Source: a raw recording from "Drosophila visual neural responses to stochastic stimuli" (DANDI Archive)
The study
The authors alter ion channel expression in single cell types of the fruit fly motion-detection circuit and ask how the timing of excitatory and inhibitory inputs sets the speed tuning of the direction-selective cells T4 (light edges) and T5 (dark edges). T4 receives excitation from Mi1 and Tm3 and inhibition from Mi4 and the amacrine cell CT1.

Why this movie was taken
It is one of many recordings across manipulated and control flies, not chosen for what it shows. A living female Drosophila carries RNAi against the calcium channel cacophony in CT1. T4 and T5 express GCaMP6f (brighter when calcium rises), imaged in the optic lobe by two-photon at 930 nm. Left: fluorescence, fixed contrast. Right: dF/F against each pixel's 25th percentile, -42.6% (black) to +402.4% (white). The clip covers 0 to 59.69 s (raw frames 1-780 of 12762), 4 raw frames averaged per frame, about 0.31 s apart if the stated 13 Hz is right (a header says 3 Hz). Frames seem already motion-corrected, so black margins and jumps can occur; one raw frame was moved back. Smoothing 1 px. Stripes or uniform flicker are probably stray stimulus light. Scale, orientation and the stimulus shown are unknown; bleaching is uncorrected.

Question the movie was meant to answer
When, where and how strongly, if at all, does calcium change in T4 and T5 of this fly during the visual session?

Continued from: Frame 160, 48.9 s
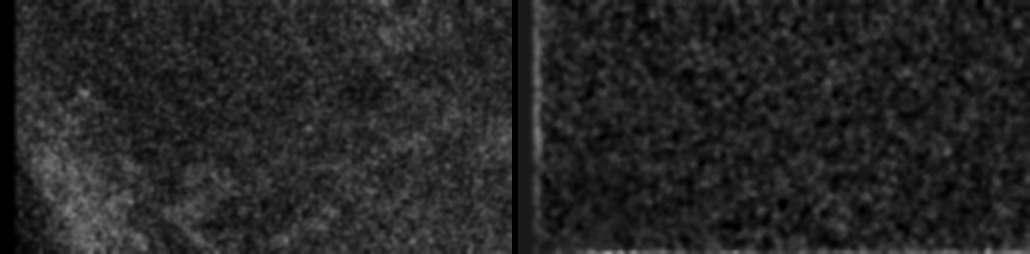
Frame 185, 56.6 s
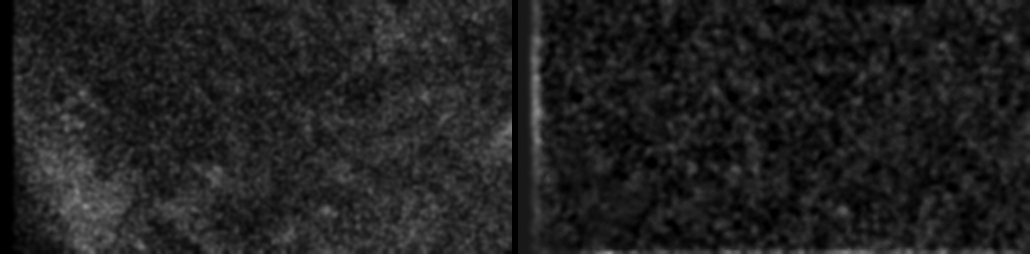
T4 and T5 stay near baseline for another eight seconds, with no lasting or shared calcium rise and no repeat of the response of 45-48 s. The stray stimulus light finishes falling by about 50 s and then stays low, so the screen is probably dark and unchanging; without a moving edge the cells have nothing to signal. The dense patch keeps its slanted shape and its own raw GCaMP6f signal while remaining flat in dF/F, so it still reports resting indicator. The short strands beside it, probably neurites, are clearer at 51.4 and 54.2 s than at 56.6 s without a matching dF/F rise, as small focal drift would produce.

One small spot, well away from the dense patch, holds its place from 52.9 to 56.6 s with at most a faint dF/F gain. It is probably a neurite or terminal in focus, though weak local calcium elevation is possible.

Silence in steady darkness, like silence in steady light, is what motion-detecting cells should show, so it tells us little about CT1.

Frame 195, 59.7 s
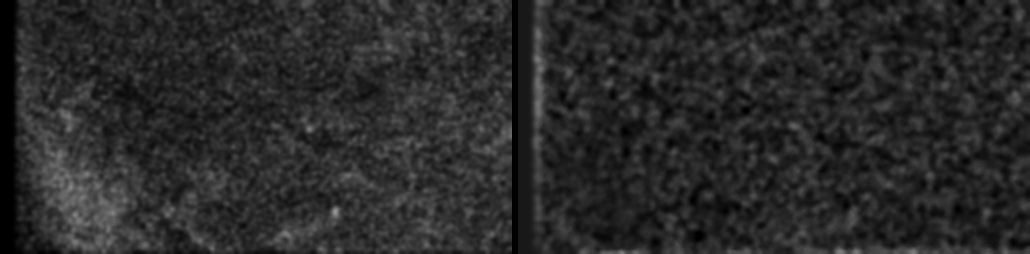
T4 and T5 end the clip near baseline, although a new light phase has probably begun. From about 57 s the stray light climbs again across the whole field, in the other flies too. Most of those flies show a strong local response by 59.1-59.7 s, including controls; this fly does not yet. The edge has perhaps not reached the visual field of the columns in this plane, which also began responding later than the other flies' at the first light rise.

At 59.1 s a faint oblique strand above the dense patch and another near the lower small spot lift slightly in raw GCaMP6f and dF/F, just as the image margin shifts; by 59.7 s the upper one is gone in dF/F. They could be a small slip or the first weak calcium signals. The dense patch stays flat apart from the added light.

Across this first minute, T4 and T5 respond four times, about 11.7-15, 23.4-26.5, 33.2-35 and 45.2-48 s, and stay quiet under steady light and darkness. The responses are probably driven by moving edges. Controls respond at the same phases, so judging CT1's weakened inhibition would need stimulus records and matched response sizes.

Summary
T4 and T5 compare signals from neighbouring points in the visual field. T4's excitation from Mi1 and Tm3 meets inhibition from Mi4 and CT1, whose output is probably weakened here by cacophony RNAi. Labelled tissue spends most of the minute near resting GCaMP6f levels: the dense patch is bright in raw fluorescence but nearly flat in dF/F at 0.0 and 59.7 s.

Four calcium responses interrupt this, at about 11.7-15.1, 23.4-26.5, 33.2-35.1 and 45.2-48 s. In each, activity travels across the tissue from one group of processes to the next and then decays. The first is the strongest and includes the dense patch, which reaches about two and a half times its resting signal at 13.5 s. A field-wide offset, equal in dim and bright tissue and so probably stray stimulus light, rises from about 8, 33 and 57 s and falls from about 20 and 46 s. The cells are silent while this light is steady. Light edges driving mainly T4, and dark edges driving mainly T5, are the likely cause. Time estimates assume the 13 Hz rate.

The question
The movie answers when and where, and partly how strongly. The largest gains lie in clumps and lobes opposite the dense patch, above the top of the dF/F scale (about 400%) at 13.2-14.2 s; the second response reaches roughly 150-200%. These values include some stray light, and part of the active tissue lies at the image border. Registration slips sideways by up to about six pixels during the first response, but resting structures shift together and return, and they stay in place during the third, so brain movement in depth is not needed to explain the signals. Five other flies, including three controls, share the stray-light time course, and most share all four response times. Responding as such is therefore not an effect of CT1. Whether CT1's weakened inhibition changes speed tuning, size or duration cannot be judged without stimulus records and matched planes.

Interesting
First, the order of recruitment reverses. The first and second responses sweep away from the dense patch's side; the third and fourth sweep back. Strands beside the dense patch open the second response at 23.4 s and close the fourth at 47.7 s. Four other flies, two of them controls, reverse at the same times. I am fairly confident that this is a retinotopic map crossed by edges in opposite directions; stimulus timestamps would confirm it.

Second, responses to the probable light edges exceed those to the dark edges that follow along the same path, clearly in the first pair and only slightly in the second. Four other flies show the same ordering, so CT1 is probably not the reason. T4 processes may be better represented in these planes, or the dark edges weaker. My confidence is low; imaging T4 and T5 separately would test it.

Third, several places light up together at 13.2-13.5 s: a streak, the dense patch and the clump opposite. They probably belong to the same columns at different stages, such as dendrites, axon bundles and lobula plate terminals. A z-stack with a neuropil marker would identify them.

